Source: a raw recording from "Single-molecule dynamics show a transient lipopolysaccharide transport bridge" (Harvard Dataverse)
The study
The authors label one subunit of the machine (LptA, B, C, D or E), which carries LPS from the inner to the outer membrane, in bacteria (inferred to be live Escherichia coli) and film single molecules by TIRF, which lights only the cell side next to the coverslip.

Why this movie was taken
It is one of several recordings comparing labelled LptB with LptC(G153R), a mutant with disrupted LptA binding, induced or uninduced. Here it is induced with arabinose (concentration unknown). Grey: LptB, the cytoplasmic ATPase of the inner-membrane complex; the file name suggests a JF dye, but tag and exact dye are unknown. Cell outlines are not shown. No stimulus during the movie. 150 frames, 0.10 s apart, 0 to 15.2 s, the start of a 51 s recording. Spot-rich 30.7 µm crop, 0.080 µm per pixel, smoothed, one static background subtracted, fixed contrast (brightest objects saturate), no bleach or drift correction. Brightness and spot counts are not comparable between movies. Spots can vanish by bleaching, blinking or leaving the lit zone; some may be dye on the glass.

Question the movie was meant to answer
How do individual LptB spots behave over time, moving or staying in place, when LptC(G153R) is induced?

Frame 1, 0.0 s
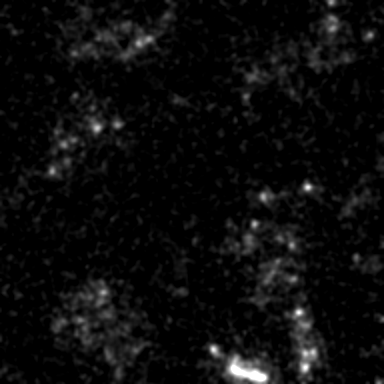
LptB is the ATPase that powers lipopolysaccharide export. In work on E. coli, an LptB dimer beneath LptF and LptG uses ATP hydrolysis to extract LPS from the inner membrane and push it through LptC onto LptA. LptA joins LptC to LptD/E in the outer membrane, forming a protein bridge across the periplasm. Outer-membrane proteins barely diffuse, and an inner-membrane protein tied to one by another bridge slows to match it [PMC5852019], so a docked complex should be held in place, while an undocked one should wander. LptC(G153R) binds LptA poorly, so its induction should leave more LptB mobile, though any normal LptC still present could keep some complexes bridged.

At this moment LptB lies in patches separated by dark gaps. Most patches are groups of rod-shaped cells lying side by side; the elongated patch at the lower right is two such rods. Within several patches, compact spots sit on a dimmer haze. The spots could be single complexes or a few overlapping ones; the haze could be LptB moving during the exposure, unassembled LptB, or fluorescence from slightly deeper in the cell. The saturated bar near the bottom holds too much signal to resolve molecules. Of the isolated spots, the two above the middle patch lie at the ends of one rod, so they are probably cellular; spots away from any cell may be dye on glass. One frame cannot separate docked from diffusing LptB; that depends on which spots persist in place.

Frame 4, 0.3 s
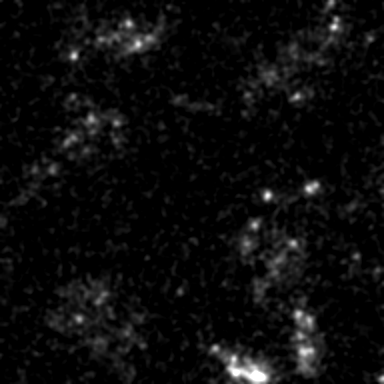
LptB already shows two behaviours. Some spots hold their place: several in and around the patches above the elongated lower-right patch, and one at that patch's upper end, stay within roughly 0.2 µm through 0.3 s. Meanwhile the haze between them reshapes from one exposure to the next, as expected if other LptB diffuses in the inner membrane, although photon noise adds to this flicker.

The steady spots could be complexes docked through remaining normal LptC, but 0.3 s is too short to exclude slow diffusion. The two just above the middle patch lie at the ends of a single rod-shaped cell, so dye on glass is a less likely reading for them than for spots away from any cell. One spot in the middle of this group lasts about 0.1 s and is then lost; bleaching, blinking, moving away or leaving the lit zone would all look the same. In the elongated patch a second spot sharpens about 1.4 µm from the steady one, in the neighbouring rod, perhaps an LptB that slowed or moved closer to the coverslip; it is a different molecule in a different cell. LptC(G153R) induction therefore has not visibly set every LptB moving, but bridging is not yet shown.

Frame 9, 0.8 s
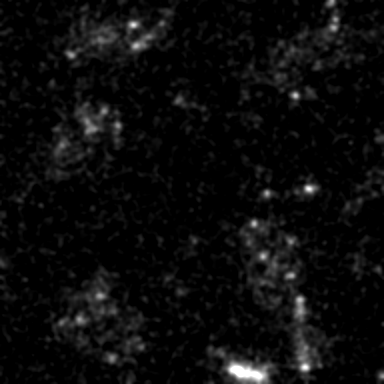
Some LptB is now appearing and then staying put, so its mobility probably changes from moment to moment. Between the middle patch and the top of the elongated lower-right patch, a spot absent at 0.4 s appears at 0.5 s and stays within about 0.4 µm through 0.8 s. A freely diffusing inner-membrane complex would probably have wandered or blurred, so this LptB may have been slowed or captured, possibly through remaining normal LptC; a dye recovering from a dark state on an already docked complex would look the same.

Holding also ends: the second spot in the elongated patch keeps its place until 0.6 s and is not distinct by 0.8 s, through release, bleaching or blinking. Other LptB has held since the first exposure: the spot at the upper edge of the middle patch stays within about 0.1 µm, and one on the patch's right side within about 0.4 µm. A dimmer spot about 1.6 µm below the edge one, visible since 0.1 s, also keeps its place. The isolated spot above the patch dims without travelling, which argues against lateral escape. The haze keeps reshaping, consistent with a mobile LptB pool.

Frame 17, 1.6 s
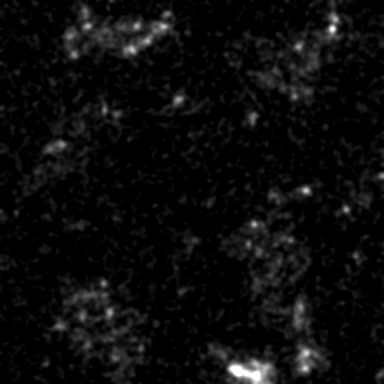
LptB in the middle patch now splits more clearly into long-held molecules and short-lived ones. The spot at the patch's upper edge stays within about 0.1 µm through 1.6 s, more than a second in place, which favours a stable anchor such as a bridge through remaining normal LptC, though dye on glass is still possible. The dimmer site below it is still occupied. On the right side, LptB in place since the start is brightest at 1.0 s, then drops out briefly and fades from 1.3 s while still near its site, so loss of its dye fits at least as well as escape. The spot that appeared at 0.5 s dims at 0.9 s and is gone by 1.1 s, as is a brighter one near the patch centre, leaving mostly haze. Their holding may have ended by release into the mobile pool, but bleaching or blinking would look similar.

The isolated LptB just above the patch, at one end of a rod-shaped cell, brightens again, shifts roughly 0.4 µm by 1.3 s, then becomes faint and spread out. Because the edge spot does not move, this is not stage drift, and it probably reflects slow diffusion followed by faster motion. My earlier argument against lateral escape of this spot is therefore weakened.

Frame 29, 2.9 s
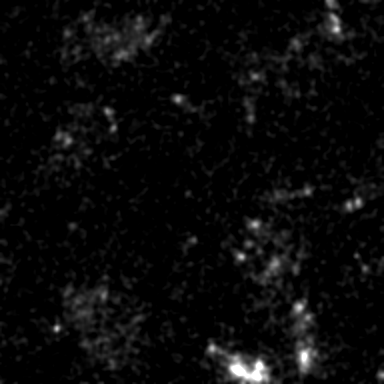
LptB holding now covers a range of durations, as expected if complexes dock and release. The spot at the middle patch's upper edge remains within about 0.1 µm through 2.9 s, so an anchor outlasting two seconds is likely, though dye on glass still fits. Below it, a spot sharpens from haze by 1.8 s, stays within about 0.3 µm until 2.7 s, and is gone by 2.9 s. Another beside it fades after 2.0 s, then a bright spot occupies almost the same site by 2.9 s. This is probably a blinking dye on a held complex, or a new LptB captured there, and it warns against counting every loss as release.

The upper end of the elongated patch goes from blurred LptB to a compact spot by 2.0 s; it shifts about 0.4 µm near 2.3 s and then stays within 0.2 µm, as if a slowed molecule had settled or been replaced by a held one. In the small patch right of the middle one, LptB smears into a streak around 2.2 s and ends as two spots, consistent with diffusion. Mobile and held LptB still coexist under LptC(G153R) induction.

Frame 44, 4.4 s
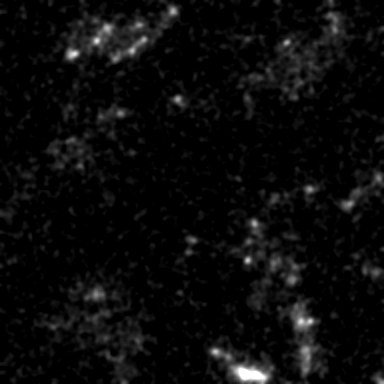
LptB now separates by how far it travels, not just how long it stays visible. The spot at the middle patch's upper edge remains within about 0.1 µm to 4.4 s and is present in every exposure, its brightness fluctuating without ever switching off. Below it, the spot present at 2.9 s shifts almost 1 µm by 3.9 s, then partly back. If it is one molecule, it is slow but not docked into a nearly immobile bridge; its steady neighbour rules out stage drift.

In the elongated patch, LptB occupies two sites about 1 µm apart until 4.1 s, one in each of the two side-by-side rods. Their brightness varies independently, as it should for complexes in different cells, and the upper-end one stays within about 0.2 µm for almost two seconds.

LptB in the upper-left patch changes from haze, with a few spots at 3.8 s, to about eight by 4.4 s. The spots appear over roughly half a second and lie in several cells of the group, so one cell surface moving closer to the coverslip would not explain them all; independent slowing, dyes recovering or chance overlap remain possible.

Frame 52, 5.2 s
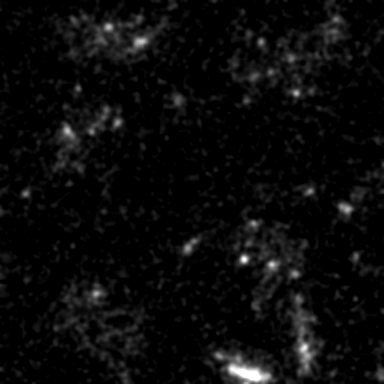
LptB keeps mixing held and mobile behaviour. In the middle patch, the upper-edge molecule remains within about 0.1 µm, now beyond five seconds in total. Below it, near the patch's left edge, another LptB dims from 4.7 to 4.9 s, then brightens within about 0.3 µm of its old place. Blinking or a brief shift away from the coverslip on a held complex fits better than release, although capture of a replacement is possible. Nearer the centre, blurred LptB sharpens by 5.1 s, probably as a molecule slows.

In the elongated patch, the upper pair gives way to a smear by 4.5 s, and LptB near the lower end, more than 2 µm away, brightens again by 4.7 s. Membrane diffusion is probably too slow for this to be one molecule.

The upper-left patch keeps six or seven spots to 4.9 s, some at sites steady within about 0.2 µm, and falls to two by 5.2 s while its haze remains. Because the losses are staggered and spread over several cells, they look like separate molecules slowing, blinking or being released, not one event.

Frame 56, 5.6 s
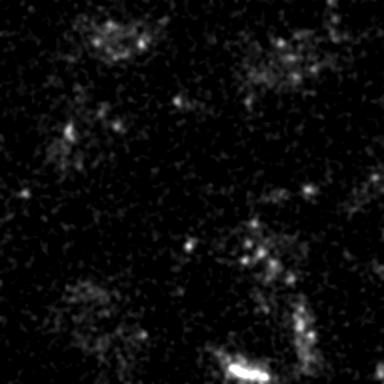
LptB in the middle patch is held at some sites while a neighbour wanders. The upper-edge molecule and the one near the left edge each stay within about 0.1 µm, whereas the rightmost moves about 0.5 µm in 0.4 s and remains compact. That displacement is plausible for ordinary inner-membrane diffusion, so I relied too much on sharpness earlier: a compact spot need not be docked.

The central LptB blurs from 5.3 s, then a spot with a tail returns near its old site by 5.6 s, as if a molecule had moved nearby or been replaced. A second spot appears about 1.2 µm away at 5.4 s and keeps its place, possibly a capture, though 0.2 s is too short to establish one. The dim LptB about 1.6 µm below the upper-edge molecule, at its site since 0.1 s, is bright at 5.3 s, nearly lost at 5.4 s, and bright again at the same place by 5.6 s. So brief a loss from so long-lived a site favours blinking on a held emitter.

In the elongated patch, LptB near the lower end spreads into haze, and two sites about 1.2 µm apart sharpen by 5.5 s, probably different molecules slowing or entering the lit zone.

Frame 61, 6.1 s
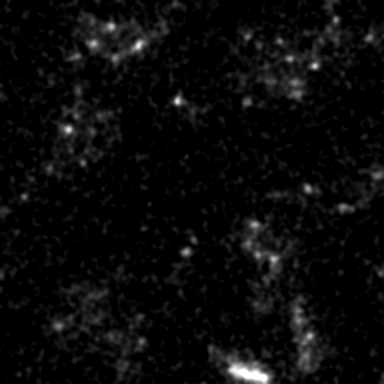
LptB in the middle patch keeps some holding sites while signal at others ends. The upper-edge molecule stays within about 0.1 µm, now past six seconds. The spot that appeared at 5.4 s dims at 5.9 s but stays within about 0.3 µm to 6.1 s, which makes capture more plausible, though 0.7 s of confinement still allows slow diffusion. The tailed LptB beside it tightens and brightens by 5.9 s, as if a molecule slowed or moved nearer the coverslip.

The left-edge LptB disappears by 5.8 s without visible travel and does not return. The rightmost one, recently mobile, lingers within about 0.2 µm before vanishing by 6.0 s. Release into fast diffusion or dye loss could explain either.

In the elongated patch, one of the two sharpened LptB sites persists within about 0.2 µm while the other dissolves into haze by 5.9 s. This separates their fates and supports independent complexes, but does not show that the survivor is bridged.

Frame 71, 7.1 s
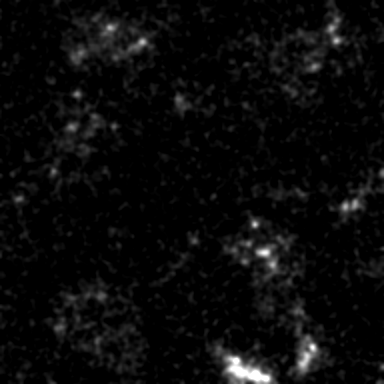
LptB keeps two long-lived sites in the middle patch while nearby molecules come and go. The upper-edge molecule stays within about 0.1 µm and is now past seven seconds; the dimmer one about 1.6 µm below it has held nearly as long. Lower down, a spot appears at 6.3 s, keeps within about 0.4 µm, then is lost by 6.8 s, consistent with brief capture, slow diffusion or dye loss. Near the centre, faint LptB gives way to an elongated double signal by 6.8 s, which turns slightly but stays put through 7.1 s. Two nearby LptB molecules would explain this better than one molecule smeared by motion, but proximity does not show a shared complex.

In the small patch to the right, LptB smears at 6.2 s, is lost by 6.3 s and is compact again within about 0.1 µm of its old site by 6.8 s. The smear suggests that it moved off and that it or another LptB stopped at the same place, though a blinking dye with a mobile neighbour would look alike. At the end of the rod-shaped cell above the middle patch, LptB present through most of the recording stretches along the cell, recompacts and fades by 7.1 s, suggesting confined diffusion or two molecules.

In the elongated patch, LptB concentrates at the lower end, then resolves into two sites by 7.1 s.

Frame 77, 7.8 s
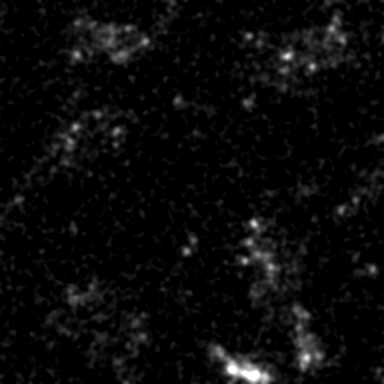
LptB in the middle patch returns repeatedly to some sites while its central signal loosens. The upper-edge molecule stays within about 0.1 µm without dropping out. At the lower left, another spot is clear at 7.4 s, nearly lost at 7.7 s and back within about 0.2 µm at 7.8 s, which favours a blinking dye on a held complex over release and recapture. The central double tightens to one spot by 7.2 s, so two molecules are less certain than I said. It then fades, briefly sharpens at 7.7 s and sinks into haze, consistent with intermittent slowing or dye fluctuation.

In the small patch to the right, two LptB spots separate gradually from about 0.8 to 1.4 µm while dimming. This argues against one rigid complex and suggests slow diffusion, because a bridge should barely move.

In the elongated patch, the two lower LptB sites dissolve by 7.2 s into signal spread along the cells, but a bright spot is back at the lower end by 7.5 s. LptB returns to this end after most losses, so the end may trap or crowd mobile LptB, or carry held complexes that blink.

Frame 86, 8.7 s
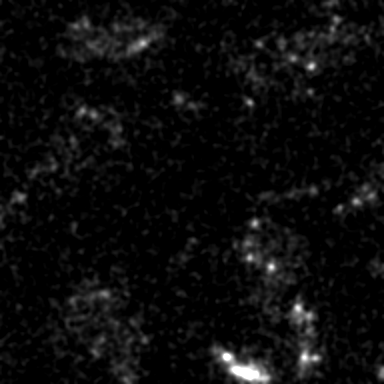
LptB in the middle patch keeps returning to a few preferred places. The upper-edge molecule remains within about 0.1 µm, now past eight seconds. The lower-left LptB shifts about 0.3 µm by 8.1 s and then stays within roughly 0.15 µm, as if slow motion ended in capture, though localization noise contributes to so small a step. Near the centre, LptB occupies two sites about 1 µm apart. The lower signal is lost by 8.4 s, whereas the upper one blurs at 8.6 s and sharpens at the same place by 8.7 s. This could be dye fluctuation on a held complex or a replacement captured there.

In the small patch to the right, LptB merges into a streak at 8.2 s and resolves into three spots by 8.7 s, consistent with diffusing molecules slowing, although one exposure is too brief to show docking. In the elongated patch, haze condenses into a compact pair at the upper ends of the two rods by 8.7 s. The pair at the lower ends, one spot in each rod, has instead persisted since about 8.2 s. Two cells each holding LptB near the same end could reflect capture, crowding at the cell pole or the way both rods meet the coverslip.

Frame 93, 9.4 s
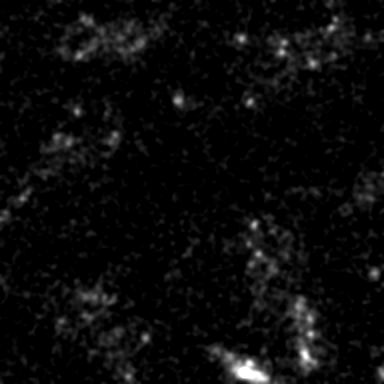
LptB in the middle patch loses one holding site while another divides into two. The upper-edge molecule stays within about 0.1 µm, now past nine seconds. The bright central LptB fades without clear travel, becoming haze by 9.2 s; release into fast diffusion or dye loss would look alike. At the lower left, LptB broadens at 8.8 s and resolves into sites about 1 µm apart by 9.2 s. One then dims as the other remains, which suggests separate molecules and leaves the capture I proposed there uncertain.

In the elongated patch, the uppermost LptB holds within about 0.2 µm before dimming at 9.4 s. In the neighbouring rod, another sharpens at 8.9 s and stays within about 0.3 µm for 0.5 s, consistent with slowing or capture.

A spot below the upper-right patch dims at 9.1 to 9.2 s and recovers at the same place by 9.3 to 9.4 s. It lies on a narrow rod-shaped cell, so a fluctuating dye on held LptB is likelier than dye on glass. In the small patch on the right, the three spots largely dissolve, the outermost last, so their sharpness was not lasting docking.

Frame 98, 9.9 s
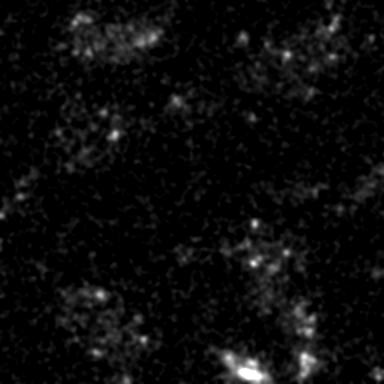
LptB in the middle patch shifts its signal between neighbouring sites while the upper-edge molecule stays within about 0.1 µm, now close to ten seconds. Near the centre, one LptB brightens by 9.5 s, blurs at 9.7 s and is lost by 9.8 s. A second, about 1 µm away, keeps within roughly 0.3 µm and is the brighter by 9.9 s. Because both are visible at 9.5 and 9.6 s, these are probably two molecules with separate fates, not one hopping.

In the elongated patch, three LptB sites about 1.2 µm apart are distinct at 9.5 s, the uppermost in one rod and the lower two in its neighbour. The uppermost dissolves into haze by 9.8 s, through release or dye loss, while the lower two stay within about 0.3 µm, consistent with holding or slow diffusion.

The LptB on the narrow rod below the upper-right patch holds until 9.7 s, then signal appears about 1.3 µm farther along the same cell and stays there. That is too far in 0.1 s for ordinary membrane diffusion, so a second molecule is likely.

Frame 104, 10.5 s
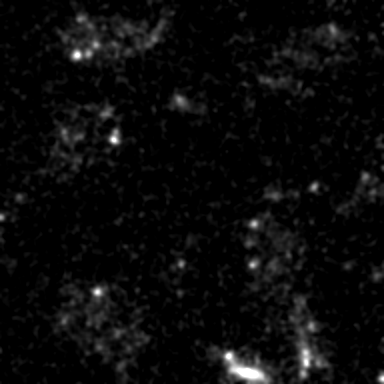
LptB at a third site in the middle patch now outlasts most molecules around it. The upper-edge molecule stays within about 0.1 µm beyond ten seconds, and the dimmer site 1.6 µm below it also persists. Lower still, the spot brighter since 9.9 s blurs at 10.1 s, then recovers within about 0.15 µm and remains to 10.5 s. Its steadiness for over half a second fits a docked complex, perhaps through remaining normal LptC, better than free diffusion. Another LptB, to their right, dims at a fixed position and is lost by 10.5 s, so dye loss is as likely as release into fast motion.

In the elongated patch, one LptB stays compact but drifts about 0.4 µm toward the upper end. That suggests slow, confined diffusion rather than bridging, since the upper-edge molecule rules out stage drift.

In the upper-right patch, LptB spots largely dissolve into haze by 10.5 s. In the upper-left one, spots about 1 µm apart sharpen, consistent with mobile LptB slowing locally.

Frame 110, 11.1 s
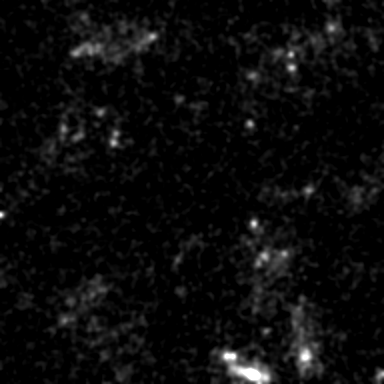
LptB at the middle patch's lower site no longer looks stably docked, whereas the upper-edge molecule stays within about 0.1 µm past eleven seconds. At 10.6 s the lower site resolves into two spots about 0.8 µm apart. The lower is lost by 10.9 s, while the upper persists within roughly 0.4 µm. Because both are visible together, this is probably a change in which molecule is seen rather than one LptB hopping. My proposal of a docked complex there is therefore weakened. Between this site and the edge, the dim long-lived LptB that has kept its place since the start holds until 10.8 s, then sinks into haze through release, blinking or dye loss.

In the elongated patch, LptB concentrates into one bright lower-end spot that stays within about 0.3 to 0.4 µm from 10.7 to 11.1 s, consistent with capture or several molecules overlapping. In the upper-right patch, a pair about 1 µm apart sharpens by 10.7 s, blurs together at 10.9 s and reappears at nearly the same sites, favouring local confinement or blinking over free diffusion.

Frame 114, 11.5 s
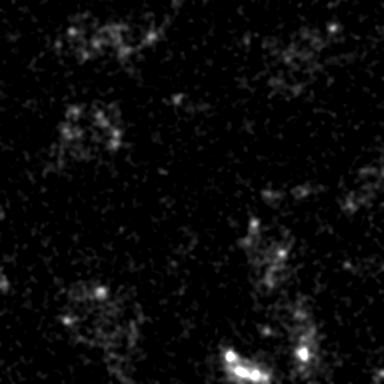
LptB in the middle patch loses one held molecule while its neighbours stay. The central spot keeps within about 0.1 µm from 11.1 to 11.4 s, then is gone at 11.5 s without visible travel. Dye loss or release into fast diffusion could explain that, and the haze below it was already present, so it is not evidence of escape. The spot about 1.6 µm to its right remains compact but moves by up to 0.4 µm, so confinement or slow diffusion fits better than rigid bridging. The upper-edge molecule stays within about 0.1 µm, and the dim site below it recovers by 11.4 to 11.5 s, so its loss at 10.9 s was probably a dye fluctuation.

The small spot below the patch disappears at 11.3 s and returns in place by 11.5 s. It lies away from any visible cell, so blinking dye on glass is likelier than held LptB.

In the elongated patch, the bright lower-end LptB stretches along the cell, then rounds up without leaving its site, now held for 0.8 s. Molecules passing a capture site, or a mobile neighbour overlapping it, would fit. The upper-right pair dissolves into haze by 11.4 s, so the confinement I favoured there was short-lived at best.

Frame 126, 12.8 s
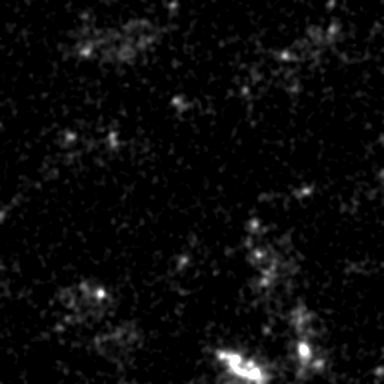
LptB in the middle patch loses one molecule into haze while fixed sites persist. The upper-edge molecule stays within about 0.1 µm, now past twelve seconds. The right-hand spot, which I read as confined or slowly diffusing, weakens from 11.6 s and is last seen faintly near the same place at about 12.3 s, so gradual dye loss or exchange with the mobile pool fits better than escape by travel. Lower down, LptB sharpens by 12.1 s, is lost at 12.3 s and is back within about 0.1 µm by 12.5 s, favouring a blinking dye on a held complex over release and recapture.

At the end of the rod-shaped cell just above the middle patch, LptB compacts by 11.6 s and keeps within about 0.3 µm for over a second, consistent with slowing or capture.

In the elongated patch, lower-end LptB is present without a break for two seconds, but from 12.5 s its peak alternates between positions about 0.7 µm apart along the cell, so more than one molecule is likely. At the matching end of the neighbouring rod, about 1.4 µm away, another appears by 12.0 s and stays within about 0.3 µm, possibly a capture. The lower-left patch keeps one LptB within about 0.1 µm while its neighbour fades; the upper-left patch largely dissolves into haze. Held and mobile pools therefore still coexist.

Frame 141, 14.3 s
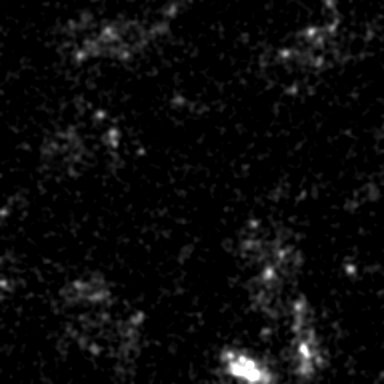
LptB in the middle patch passes from a pair to one held molecule. The two spots lie about 0.8 µm apart along the axis of one rod and overlap until 13.3 s. The lower is then lost, while the upper stays mostly within about 0.2 µm from 13.5 to 14.3 s, so this is probably two molecules with different fates, not one hopping. The upper-edge molecule is dim for one exposure at 14.1 s and is otherwise unchanged within about 0.1 µm, now past fourteen seconds.

In the rod-shaped cell just above the middle patch, LptB held at one end for over a second smears along the cell by 13.1 s and then sinks into haze. Release into diffusion explains this better than bleaching, though a mobile neighbour could add the streak.

In the elongated patch, the lower-end LptB holds past three seconds as its neighbour fades and others sharpen briefly higher up. Right of the middle patch, a spot appears at 13.1 s at the end of a dim rod, dims and recovers there while wandering over about 0.5 µm. That wandering and the cell beneath it make LptB confined near the pole likelier than dye on glass.

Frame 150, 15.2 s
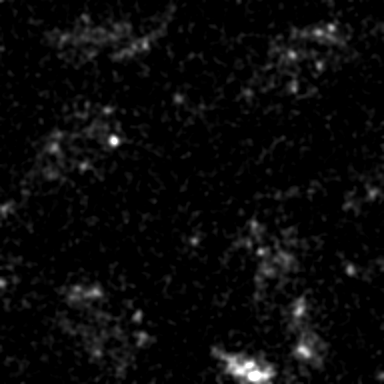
LptB in the middle patch loses a held molecule. The lower spot, in place since 13.5 s, spreads into haze at 14.5 s and a streak toward its upper-right neighbour at 14.6 s, re-forms weakly near its old site at 14.7 s, then dissolves by about 15 s. Release into diffusion would make the streak, but the brief return means that dye fluctuation beside a mobile neighbour fits about as well. The upper-edge molecule stays within about 0.1 µm after about fifteen seconds. Over that time it has faded by only about a tenth, with no clear step and no dark exposure, so a very stable emitter, or several, is likelier than one ordinary dye.

In the patch at the left, a paired LptB signal lying along one rod tightens by 15.1 s into one spot that grows brighter than either part. Two molecules coming together, or one moving closer to the coverslip, explains the gain better than loss of a neighbour.

In the elongated patch, lower-end LptB holds past four seconds, while the upper-end spot stretches along the cell and recompacts about 0.4 µm lower, consistent with slow diffusion. The spot at the end of the dim rod to its upper right dims and recovers near its place.

Under LptC(G153R) induction, held and mobile LptB still coexist; this movie alone cannot show whether remaining normal LptC provides the anchors.

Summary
LptB is the inner-membrane ATPase that, in other work, powers LPS extraction by LptF and LptG; LPS then passes through LptC onto LptA. A complete bridge to LptD/E should hold LptB nearly still, as another transenvelope bridge does to an inner-membrane protein [PMC5852019], whereas an unbridged complex should diffuse. LptC(G153R) binds LptA poorly, so its induction should loosen that hold.

From 0.3 s onward, held LptB and changing haze share the same groups of rod-shaped cells. In the middle patch, the upper-edge molecule stays within about 0.1 µm in every exposure, fading only about a tenth by 15.2 s, and a dimmer one 1.6 µm below it keeps its place nearly throughout. Other nearby LptB lasts tenths of a second to seconds. Some stays compact while moving, such as a spot that travels about 0.5 µm between 5.2 and 5.6 s. A held spot smears before it is lost near 13.1 s, suggesting release; a similar smear at 14.5 s is followed by a brief return. In the elongated patch, two side-by-side rods, LptB returns to the lower end from early on and stays there unbroken from 10.7 s, probably as several molecules. No progressive change in mobility is evident.

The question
The movie answers this partly. Under LptC(G153R) induction, some LptB spots stay in place while others move, and some probably switch. The upper-edge and dimmer lower sites show holding best. However, the upper-edge signal never switches off, so it could be a stable dye on glass or several emitters. Compact motion at 5.2 to 5.6 s, and two spots separating from about 0.8 to 1.4 µm at 7.1 to 7.8 s, show mobility best. Switching is weaker because bleaching, blinking and overlapping molecules can imitate it. A rough comparison with two other induced and two uninduced recordings found no sign that induction leaves fewer held spots: spots belonging to tracks of a second or longer were 20 to 38% with induction and 16 to 20% without. Brightness and cell crowding differ between fields, so this neither supports nor excludes an effect of G153R. The movie cannot identify the anchors as bridges through normal LptC. Careful tracking of more cells, with matched labelling, is needed.

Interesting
Signal returns to the same sites. The lower-left patch has LptB near one end of a rod at 0.0, 4.4, 10.5 and 15.2 s, but not at 7.8 s, and within 0.2 µm far more often than at almost any other place in that patch. It could be a blinking held complex or a site that recaptures LptB. Recurrence is fairly sure, its cause is not; varying laser power, fixed cells and two-colour LptB labelling would help separate these.

In the rod at the right edge of the left patch, a bright LptB spot is nearly in place at 10.5 and 15.2 s, with about twice the signal of the two dimmer spots there at 7.8 s. Several complexes might gather at one site, but overlap or a change in depth is as likely. Stepwise bleaching and labelled LptD could test this; confidence is low.

The saturated bar rearranges throughout, with separate peaks coming and going, for example at 7.0, 8.7, 12.3 and 15.2 s. It could be one or more cells rich in LptB with mobile molecules rather than a rigid aggregate. An uninduced recording also contains saturated rod-like objects, so the bar is probably not caused by G153R. Unsaturated imaging with cell outlines and photobleaching recovery could test this.

